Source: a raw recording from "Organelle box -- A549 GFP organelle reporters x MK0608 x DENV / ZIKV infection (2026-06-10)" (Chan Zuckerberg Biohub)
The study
Live A549 human lung adenocarcinoma cells carrying one GFP organelle marker and one mCherry virus reporter were imaged with or without virus, in MK-0608 (a chemical inhibitor of viral genome replication) or its solvent DMSO.

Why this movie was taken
It is one of 15 fields with this marker from well D3, dengue virus plus 30 uM MK-0608; other wells give infected DMSO and uninfected DMSO or drug comparisons. Nobody chose it for what it shows. Top left: GFP-G3BP1, a stress granule marker. Top right: label-free phase, one plane. Bottom left: mCherry pAL40, a DENV infection sensor; from general knowledge, not the record, such sensors sit in the endoplasmic reticulum and move to the nucleus when cut by the viral protease. Bottom right: merge, GFP green, mCherry magenta. Four frames, at 0, 6, 12 and 18 h after the first; filming began a few hours after virus addition. Dose and time of drug addition are not stated. Spinning-disk confocal, 0.352 µm per pixel. GFP is a maximum projection that may miss some depth; gamma is 0.7, bright parts can saturate, and bleaching, drift and focus are uncorrected. Cells can move, divide or detach unseen between frames.

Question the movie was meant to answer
Do the distributions of G3BP1 and the dengue sensor change over 18 h in virus-exposed, MK-0608-treated cells, and in which cells?

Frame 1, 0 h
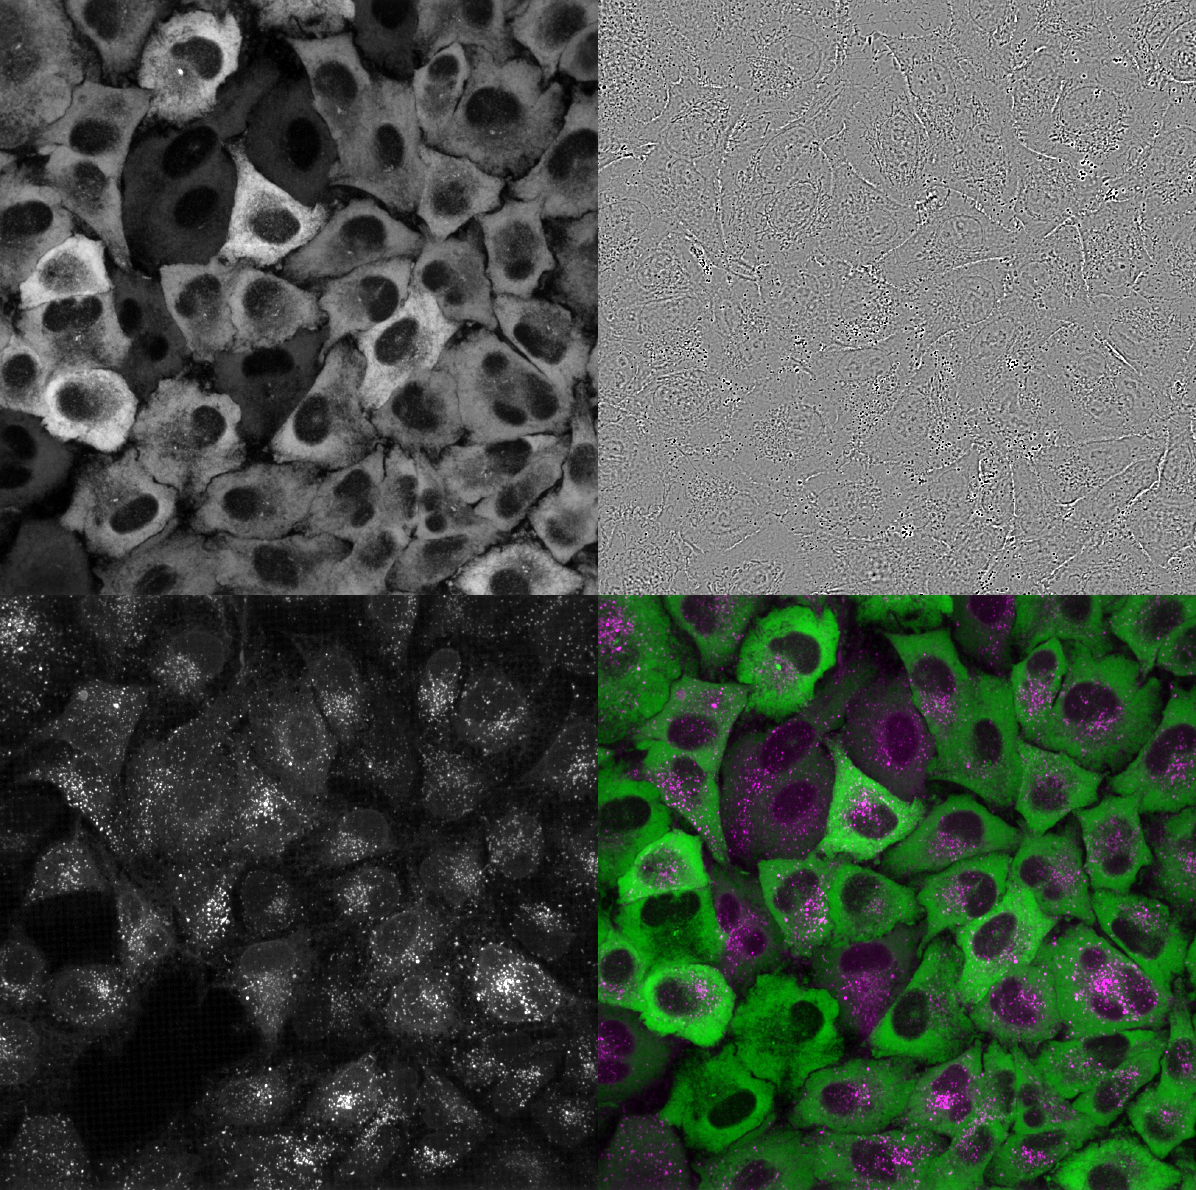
These A549 lung cells report on two things: translational stress and dengue protease activity. G3BP1 is an RNA-binding protein that normally stays dispersed in the cytoplasm. When translation initiation stalls, it condenses with the released mRNAs into stress granules, a response that flaviviruses are known to dampen. Dengue translates and copies its RNA at the ER, where its NS2B-NS3 protease should cut the sensor and send mCherry to the nucleus. MK-0608, a nucleoside analogue, should block genome copying and so keep protease levels low, although incoming genomes can still be translated.

The cells now look largely unstressed. G3BP1 fills the cytoplasm smoothly and is excluded from nuclei, with no field-wide granules; one strongly expressing cell has a single bright focus beside its nucleus, and others have only faint specks. Expression varies widely between neighbours, several of which are binucleate.

The sensor forms perinuclear puncta over a dim haze, with no strongly filled nuclei. The puncta are probably mCherry accumulating in lysosomes, where it resists degradation. Nuclei look tinted in the merge mainly where G3BP1 is low. A few G3BP1-positive cells lack sensor altogether and cannot report infection. Nothing yet identifies an infected cell, as expected either early in infection or under effective drug.

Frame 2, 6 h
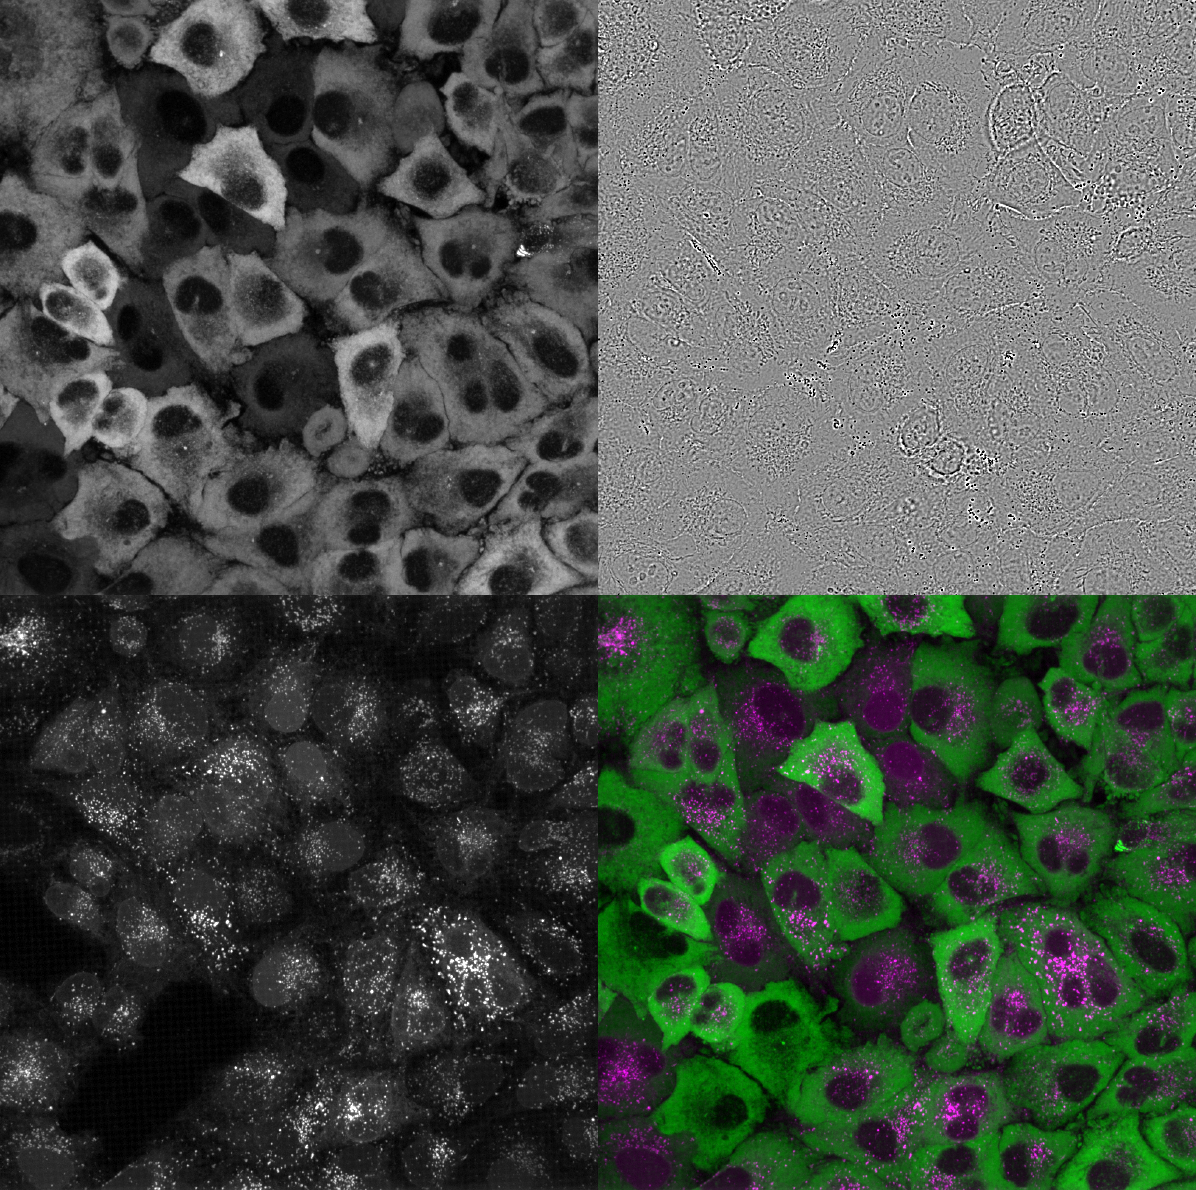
The cells keep proliferating, so neither virus nor drug has stopped their cycle. Two strongly G3BP1-expressing cells have each apparently been replaced by a pair of small, equally bright daughters, which fits inherited expression level. Another cell has rounded up, with G3BP1 spread through it and no dark nucleus, as expected once the nuclear envelope breaks down. A small rounded pair elsewhere in the field is probably finishing division. One small, shrunken-looking cell is the exception to smooth G3BP1: the protein is gathered into bright clumps at one end and fine specks around a still-dark nucleus, with little left dispersed. That could be stress granules, or aggregates in a dying cell.

In spread cells G3BP1 remains smooth, with only occasional single foci, so there is still no sign of a broad translational block.

Sensor puncta persist and look larger and brighter in one trinucleate cell, consistent with continued lysosomal build-up. Several nuclei now stand out with a dim, even mCherry fill, clearest in low-G3BP1 cells. Those cells already carried more cytoplasmic sensor at 0 h, so this need not mean they are more infected. About one in eight sensor-positive nuclei is now at least twice as bright as its cytoplasm, against about one in twenty in uninfected fields: slight protease cleavage is possible but not yet clear. The sensor-negative cells show similarly smooth G3BP1.

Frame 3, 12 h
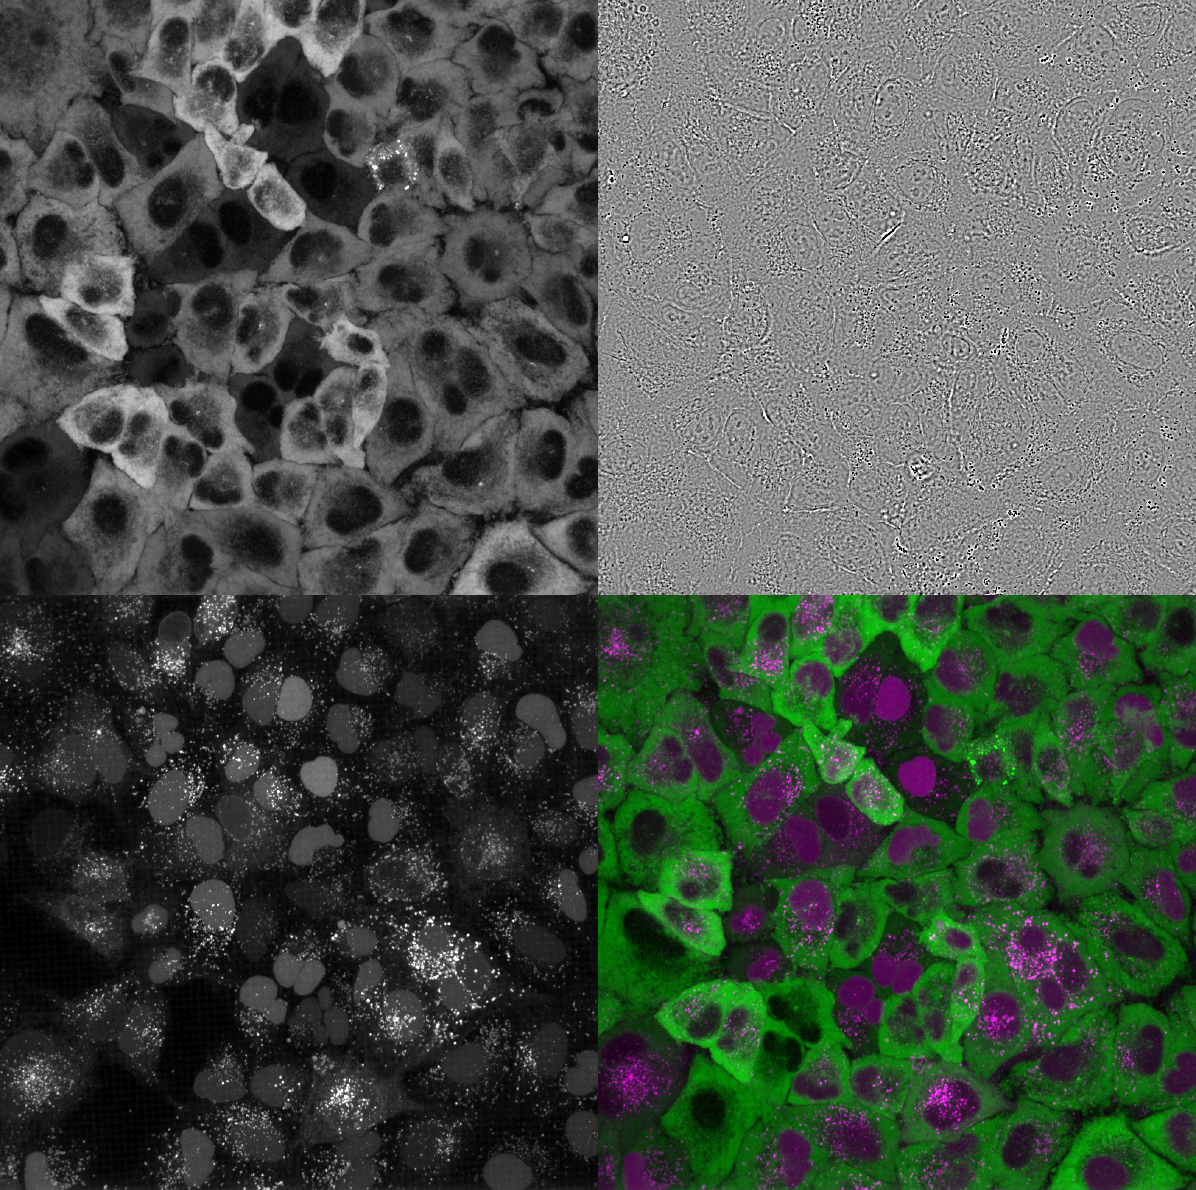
Many cells have probably cut the dengue sensor. mCherry fills their nuclei smoothly, at least twice as bright as the surrounding cytoplasm in just over half of sensor-positive cells, where at 6 h this was true of about one in eight. The fill is strongest in two low-G3BP1 cells, while neighbouring nuclei range from moderate to dark, so focus drift alone is an unlikely cause. Nor is slow basal cleavage or free mCherry: in uninfected fields, with drug or vehicle, only 2-4% of nuclei are filled this way at 12 h. Viral protease is therefore the best explanation, although nothing here stains it. Incoming genomes may have been translated enough to make it, or the drug may be blocking replication incompletely. In two infected fields without drug about 90% of nuclei are already filled by now, so the drug-treated cells seem to lag rather than escape. Puncta persist, especially in the trinucleate cell, so cleavage adds to the lysosomal-type signal; uninfected cells have such puncta too.

G3BP1 stays smooth in the nuclear-sensor cells, so apparent cleavage does not bring stress granules with it. One small cell does carry many bright G3BP1 clusters around a dark nucleus with little sensor fill, perhaps stress granules or a dying cell's aggregates. Proliferation continues: the rounded pair has probably spread into two cells, and other strongly expressing cells now have matching neighbours. Sensor-negative cells still cannot report.

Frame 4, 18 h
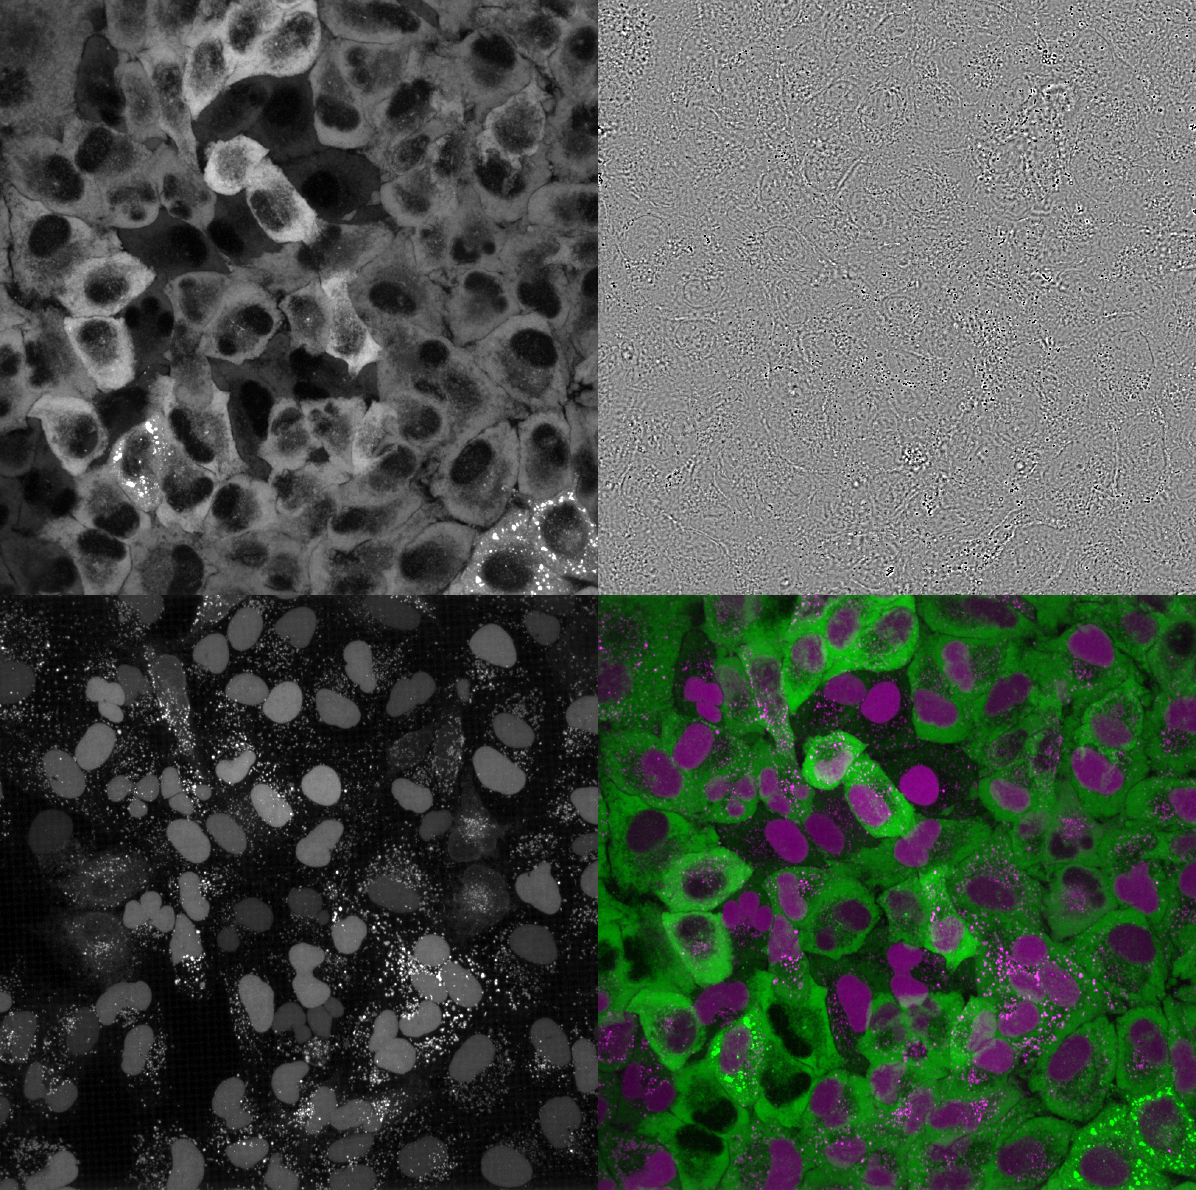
Nuclear mCherry has become the rule: in nearly nine of ten sensor-positive cells the nucleus is at least twice as bright as its cytoplasm, up from just over half at 12 h. The two brightest nuclei gained only about 10-20%, so the main change is that more cells have crossed over. A few cells keep a perinuclear haze around darker nuclei, suggesting mostly uncut sensor. Uninfected fields still have only 3-4% filled nuclei, so slow basal cleavage cannot explain this; viral protease made despite MK-0608 probably does. Infected fields without drug reached the same state by about 12 h, which suggests that the drug delays the protease signal but does not prevent it, though each condition comes from one well.

G3BP1 now condenses in a few cells: one cell and a neighbouring pair, apparently moderate to strong expressers that were smooth at 12 h, carry many bright cytoplasmic clusters. Their spread shape and intact nuclei favour stress granules over death. In other work excess G3BP1 alone can drive assembly (PMC13036192), but dose is unlikely to be the trigger here: equally strong expressers in uninfected fields stay smooth, and in infected fields without drug granules also form in dim cells. The granule-bearing nuclei hold moderate sensor, and most nuclear-sensor cells remain smooth. The single granule cell is probably one of two sisters born before 6 h; the other has smooth G3BP1 and about half as much nuclear sensor. The small clustered cell from 12 h is no longer recognisable; its granules may have dissolved, or it detached.

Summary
These A549 cells carry two reporters. G3BP1 stays dispersed in the cytoplasm until stalled translation, or an excess of G3BP1, condenses it into granules. The dengue sensor should sit at the ER and release mCherry to the nucleus when viral NS2B-NS3 cuts it. MK-0608 should hold down genome copying, but not translation of incoming genomes.

At 0 h, G3BP1 was smooth in nearly every cell, and the sensor showed perinuclear, probably lysosomal, puncta over a dim haze. Cells kept dividing. The share of sensor-positive nuclei at least twice as bright as their cytoplasm rose from about 4% at 0 h to 12%, 55% and 87% at 6, 12 and 18 h, while the cytoplasmic haze largely cleared, as expected if the ER pool had been cut. A few cells kept the haze. G3BP1 clustered in one small cell at 6 h, one small cell at 12 h and three spread cells at 18 h. Elsewhere it stayed smooth.

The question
Largely answered. The sensor moves to the nucleus in most sensor-expressing cells, at all G3BP1 levels. One uninfected field each with vehicle and drug stayed at 2-8% throughout, so the shift depends on virus exposure and is most simply read as viral protease activity, though no viral protein is stained. Two infected vehicle fields reached 60-75% by 6 h and about 90% by 12 h, so the drug-treated cells appear delayed by roughly 6 h, not protected; a second field of this well agrees. These are single wells, so the size of the delay is provisional.

G3BP1 changes only rarely. Most nuclear-sensor cells have no granules, so the two responses are not coupled cell by cell. At 18 h granules occurred in infected fields with or without drug and in neither uninfected field, which points to virus exposure more than to G3BP1 dose. In the vehicle fields many cells also gathered G3BP1 in a patch beside the nucleus; these drug-treated cells did not. Sensor-negative cells cannot report, and six-hour gaps could hide short-lived granules.

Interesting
1. The low-G3BP1 cells are among the first with filled nuclei (6 and 12 h). In other work G3BP1, G3BP2 and CAPRIN1 support interferon-driven antiviral translation (PMC4081823), so such cells might be more permissive. More likely they simply express more sensor: their cytoplasmic signal was already about 1.8 times that of other cells at 0 h, low-G3BP1 cells in uninfected fields show the same bias, and nuclear signal did not follow G3BP1 level across the other cells. Moderate confidence in the sensor difference. Test: normalise nuclear to total sensor in each cell, deplete G3BP1 and stain for viral protein.

2. Kinship does not seem to decide which cells form granules. The neighbouring pair with granules at 18 h were already two separate cells at 0 h, while the single granule cell probably has a sister, born before 6 h, that stayed smooth and has about half its nuclear sensor. Individual viral load or stress timing may matter more. Moderate confidence in the granules, lower in the tracking. Test: image every 10 minutes, co-stain eIF3 or poly(A) RNA, and add cycloheximide, which should dissolve true stress granules.

3. The G3BP1 patch beside the nucleus in infected vehicle fields at 18 h is absent here. It may mark viral replication sites or sequestered G3BP1, and so need the genome copying that MK-0608 blocks, or it may simply appear later under drug. Low confidence in the cause. Test: stain double-stranded RNA with G3BP1 and film drug-treated cells for longer. Many cells here also have several or lobed nuclei, but so do the uninfected cells, so the line itself is a sufficient explanation.

